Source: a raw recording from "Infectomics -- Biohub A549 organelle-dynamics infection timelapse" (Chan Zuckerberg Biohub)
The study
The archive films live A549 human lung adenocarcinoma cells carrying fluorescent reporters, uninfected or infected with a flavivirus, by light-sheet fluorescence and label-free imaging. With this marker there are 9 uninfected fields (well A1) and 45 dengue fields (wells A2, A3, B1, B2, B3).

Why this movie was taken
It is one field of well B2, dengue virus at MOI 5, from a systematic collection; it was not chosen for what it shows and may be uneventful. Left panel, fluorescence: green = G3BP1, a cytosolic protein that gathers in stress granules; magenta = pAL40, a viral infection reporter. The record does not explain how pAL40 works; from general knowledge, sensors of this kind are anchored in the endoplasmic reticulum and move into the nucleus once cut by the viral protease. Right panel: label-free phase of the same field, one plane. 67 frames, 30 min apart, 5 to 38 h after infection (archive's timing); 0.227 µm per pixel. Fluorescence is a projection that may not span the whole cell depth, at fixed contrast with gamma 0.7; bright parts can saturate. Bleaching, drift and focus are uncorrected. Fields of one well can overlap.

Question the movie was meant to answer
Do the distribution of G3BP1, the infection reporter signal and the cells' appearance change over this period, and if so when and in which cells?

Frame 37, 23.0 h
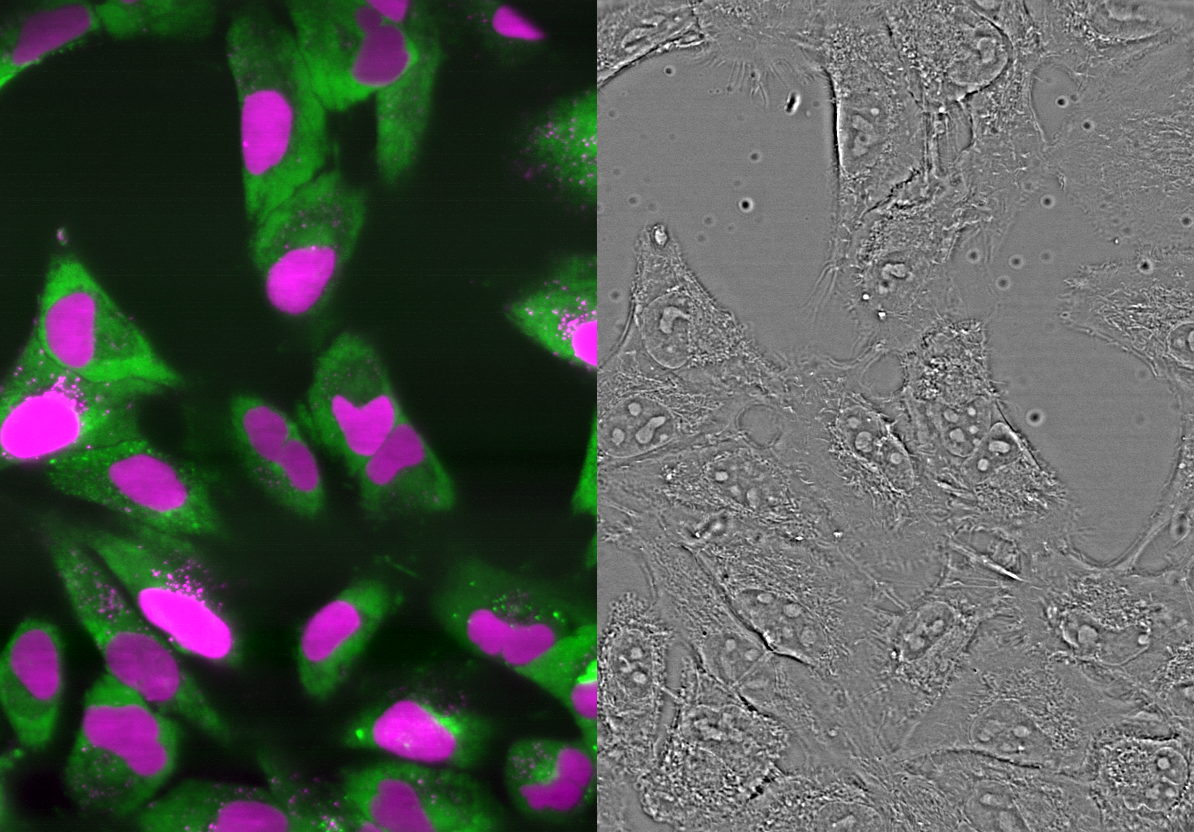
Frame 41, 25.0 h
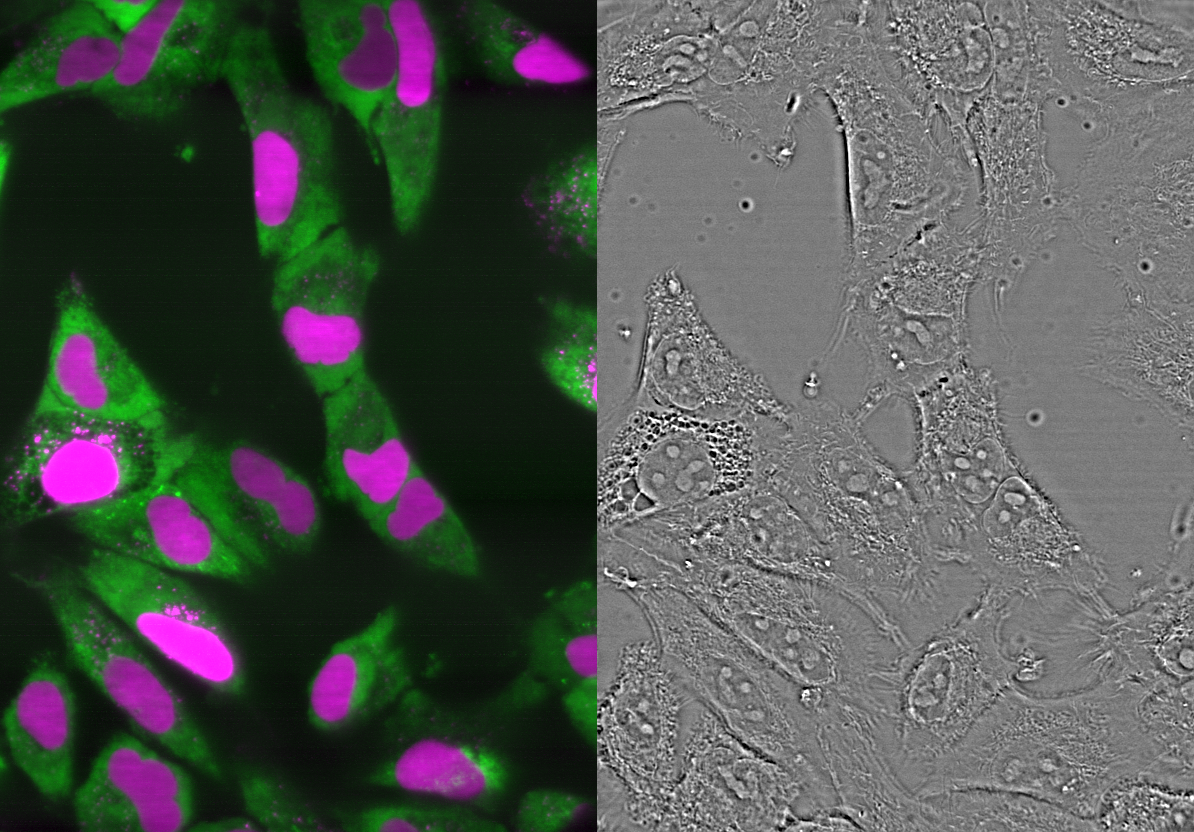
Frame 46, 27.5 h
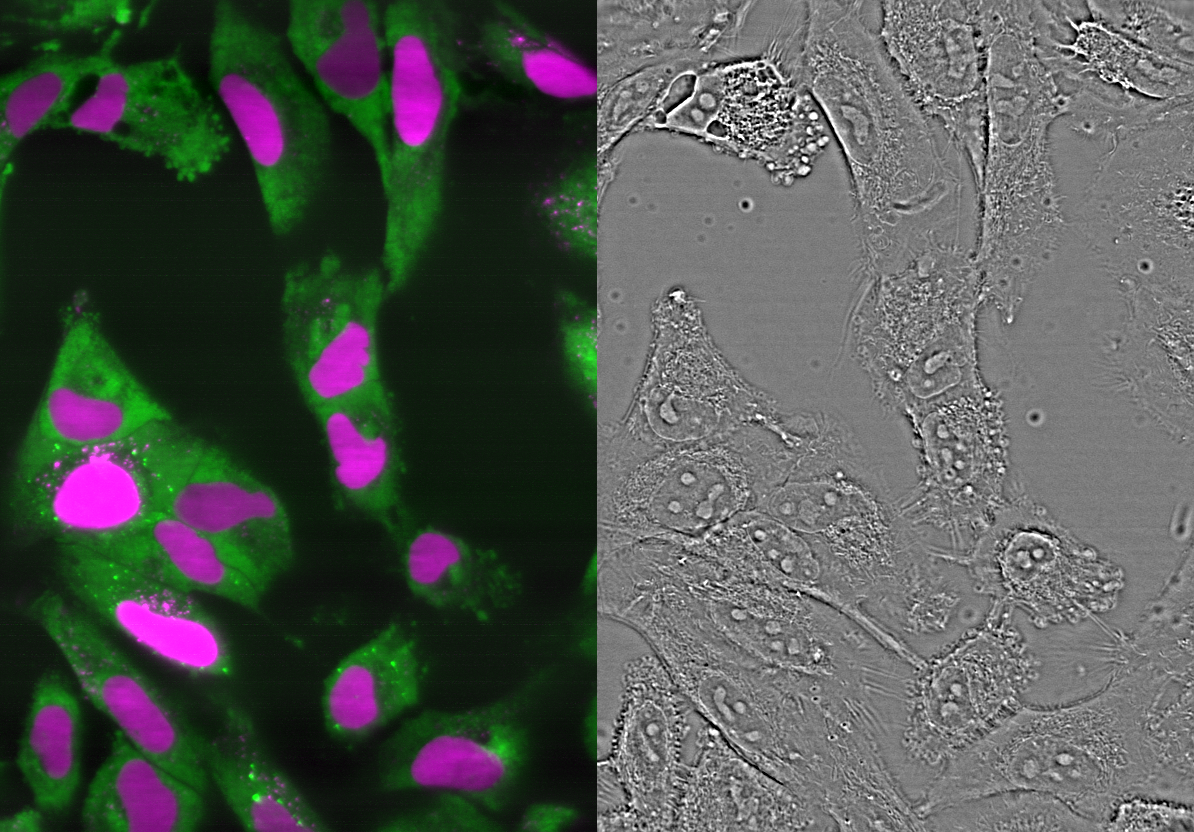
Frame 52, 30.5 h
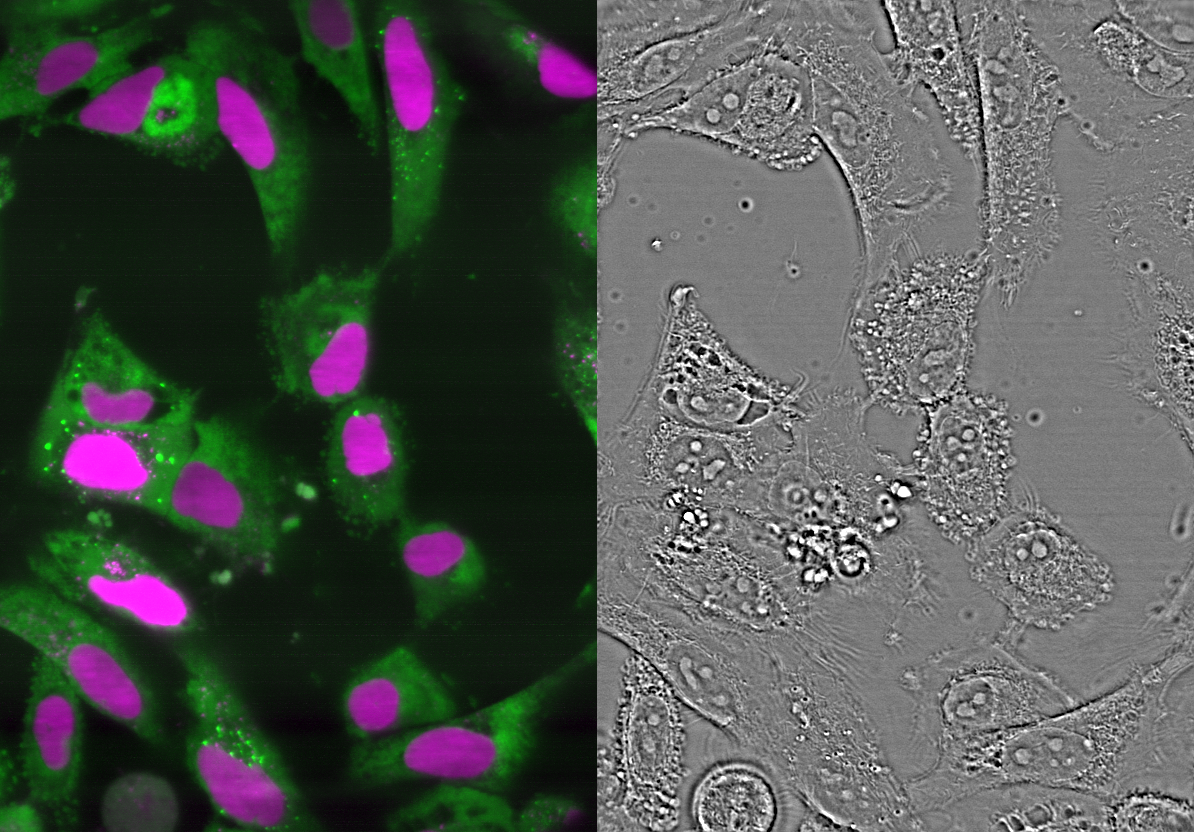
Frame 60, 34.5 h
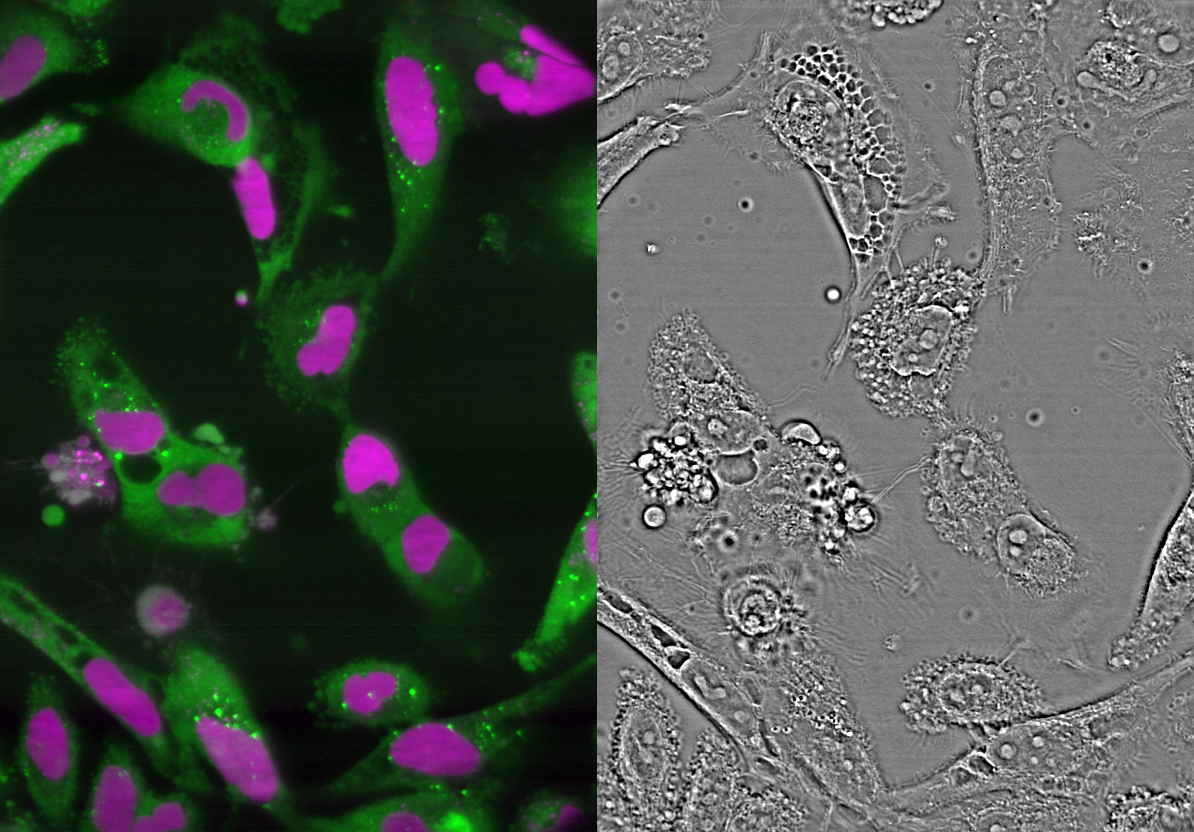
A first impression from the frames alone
Vacuolation comes as a self-limiting episode of a few hours that appears in one cell after another. Seen: vacuoles pack the left-edge cell at about 24-26.5 h and are gone by 27 h. They then appear in the upper-left cell (26-28.5 h), the triangular cell (from 28 h), the lower high-reporter cell (31 h) and the honeycombed cell (32.5-36 h). The earlier notes missed one more case: the thin process of the elongated lower-left cell holds a chain of G3BP1-excluding holes at about 33-35 h, mostly gone by 37 h. Most cells recover, while the lower high-reporter cell goes straight on to die. Inference: this resembles a timed, reversible membrane-traffic event such as macropinocytosis, endolysosomal swelling through loss of PIKfyve function, or ER dilation, rather than a terminal cytopathic stage. Onsets that differ by up to about 9 h argue against one shared osmotic shock.

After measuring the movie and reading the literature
Dengue-exposed cells fill with vacuoles; many clear them
In dengue-exposed cultures, but not in the frames viewed from two uninfected fields, single cells filled with clear bubbles at different times, and 8 of the 11 cells followed cleared or mostly cleared them, six of these within about 3 hours.

Not testable here: which compartment swells, whether infection of the same cell causes it, and whether it changes survival. The movies have no compartment marker, all uninfected fields come from one well, and I did not score non-vacuolating cells.

What is seen is that single cells in dengue-exposed fields fill with clear, round lumens and often lose them. Of 11 cells followed, 6 cleared within about 2.5-3.5 h, 2 cleared slowly or incompletely, and 3 did not. In the main field the left-edge cell is normal at 23.5 h, packed by 25-26 h and clear at 27 h, with lumens 0, 6, 23, 34, 40, 39, 24, 4. The upper-left and elongated cells clear, the honeycombed cell nearly does, the triangular cell keeps large vacuoles, and the lower high-reporter cell dies. In A2 a large cell goes from 3 to 82 to 4 lumens in 3 h, though some holes return later, and its neighbour follows about an hour behind. In B1 two clear and one does not in the frames seen. A3 has vacuolated cells, not followed.

Two uninfected fields show no packed cell in nine viewed frames each. A texture score over all frames stays at or below 1.05% in them against 7.5-10.5% maxima in dengue, debris included. A second counter did not separate the groups cleanly. With gaps of 1.5-4.5 h between viewed control frames, a short episode could have been missed by eye.

Could the display create this? Phase is a single plane and fluorescence a projection, but the holes coincide in both, so focus alone does not explain them. Projection could hide small lumens, and crowding by vacuoles could hide G3BP1 spots; the left-edge and A2 large cells had few spots before vacuolation too, so masking is not the whole account.

After clearing, 3 of 8 cells died or rounded with debris in 2-7 h, 2 are unclear and 3 remained attached. So the first reader's contrast with a terminal stage is not established.

A lead: G3BP1 spots rise as lumens vanish in 3 of 8 cleared cells, weakly in 1, and not in 4. Spots also occur without vacuoles. The A2 large cell, the strongest example, has almost no reporter.

Nearest opened papers: a Zika review describing ER-derived vacuoles leading to death and BK polyomavirus transient vacuoles. New here is the timing in single dengue-exposed cells; the mechanism remains inference.

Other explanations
Endolysosomal swelling, including PIKfyve loss (about 35%): round, rapid, reversible lumens fit; no marker tests it. Macropinocytosis (about 10%): filling looks perinuclear, but 30 min sampling could miss uptake at the edge. Response to debris or progeny from lysed cells (about 15%, overlapping the lysosomal option): a dead cell lies near the A2 large cell before onset; the B2 left-edge cell vacuolates at 24 h, before adjacent debris arrives at 28 h. Shared osmotic shock: disfavoured by staggered onset. Light damage: not favoured, because uninfected fields lack it in viewed frames, but infection could sensitise cells. Focus artefact: rejected where phase and G3BP1 agree (left-edge, A2 large, elongated, honeycombed). Infection not required: the A2 large cell has almost no reporter signal, so it may lack the reporter or be uninfected; this counts against tying every episode to infection of that cell.

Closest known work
Nearest opened: PMC6971992 (passages), a review of Zika and the ER citing Monel et al. 2017 (not opened): extensive ER-derived vacuoles seen by time-lapse and electron microscopy, ending in paraptosis-like death. Same: flavivirus and massive vacuoles. Differs: Zika; no clearing described in the passages read. Nearest for reversibility, opened: PMC11581322 (passages): BK polyomavirus causes transient endolysosomal vacuoles and a late wave beside lysed cells. Differs: DNA virus, entry-driven, lasting about a day or more. PMC11721386 (opened, keyword passages): mentions dilated ER cisternae holding virions, no transient vacuolation in the passage found. Not opened, abstracts only: PMC8121593 (dengue exposure vacuolates blood phagocytes) and PMC10803372 (drug inhibition of PIKfyve gives reversible vacuoles). Left as new: fill-and-clear timing in single cells of dengue-exposed A549 cultures, and spots at clearing in some cells; the search was limited.

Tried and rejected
Clustered dark-texture score: separates dengue from control but counts debris and misses much of a vacuolated cell in its own overlay. Field lumen counter: finds the visible cells but also marks about 100-200 false items in controls; not used as proof. First tracking run lost the left-edge nucleus and returned nothing for the A2 neighbour; redone in a check. Triangular-cell counts are unreliable because the tracker jumped to the neighbour. B1 lower-left counts come from a tracker that merged nuclei at frames 42-44, and its lumen counts (35 to 14, then 28 again at frame 52) do not show clean clearing; the images do. A2 large cell lumens rise again to 23 by frame 59, as larger holes reappear at its edge, so its clearing is not permanent. Reporter in lumens: looked for by eye, not seen.

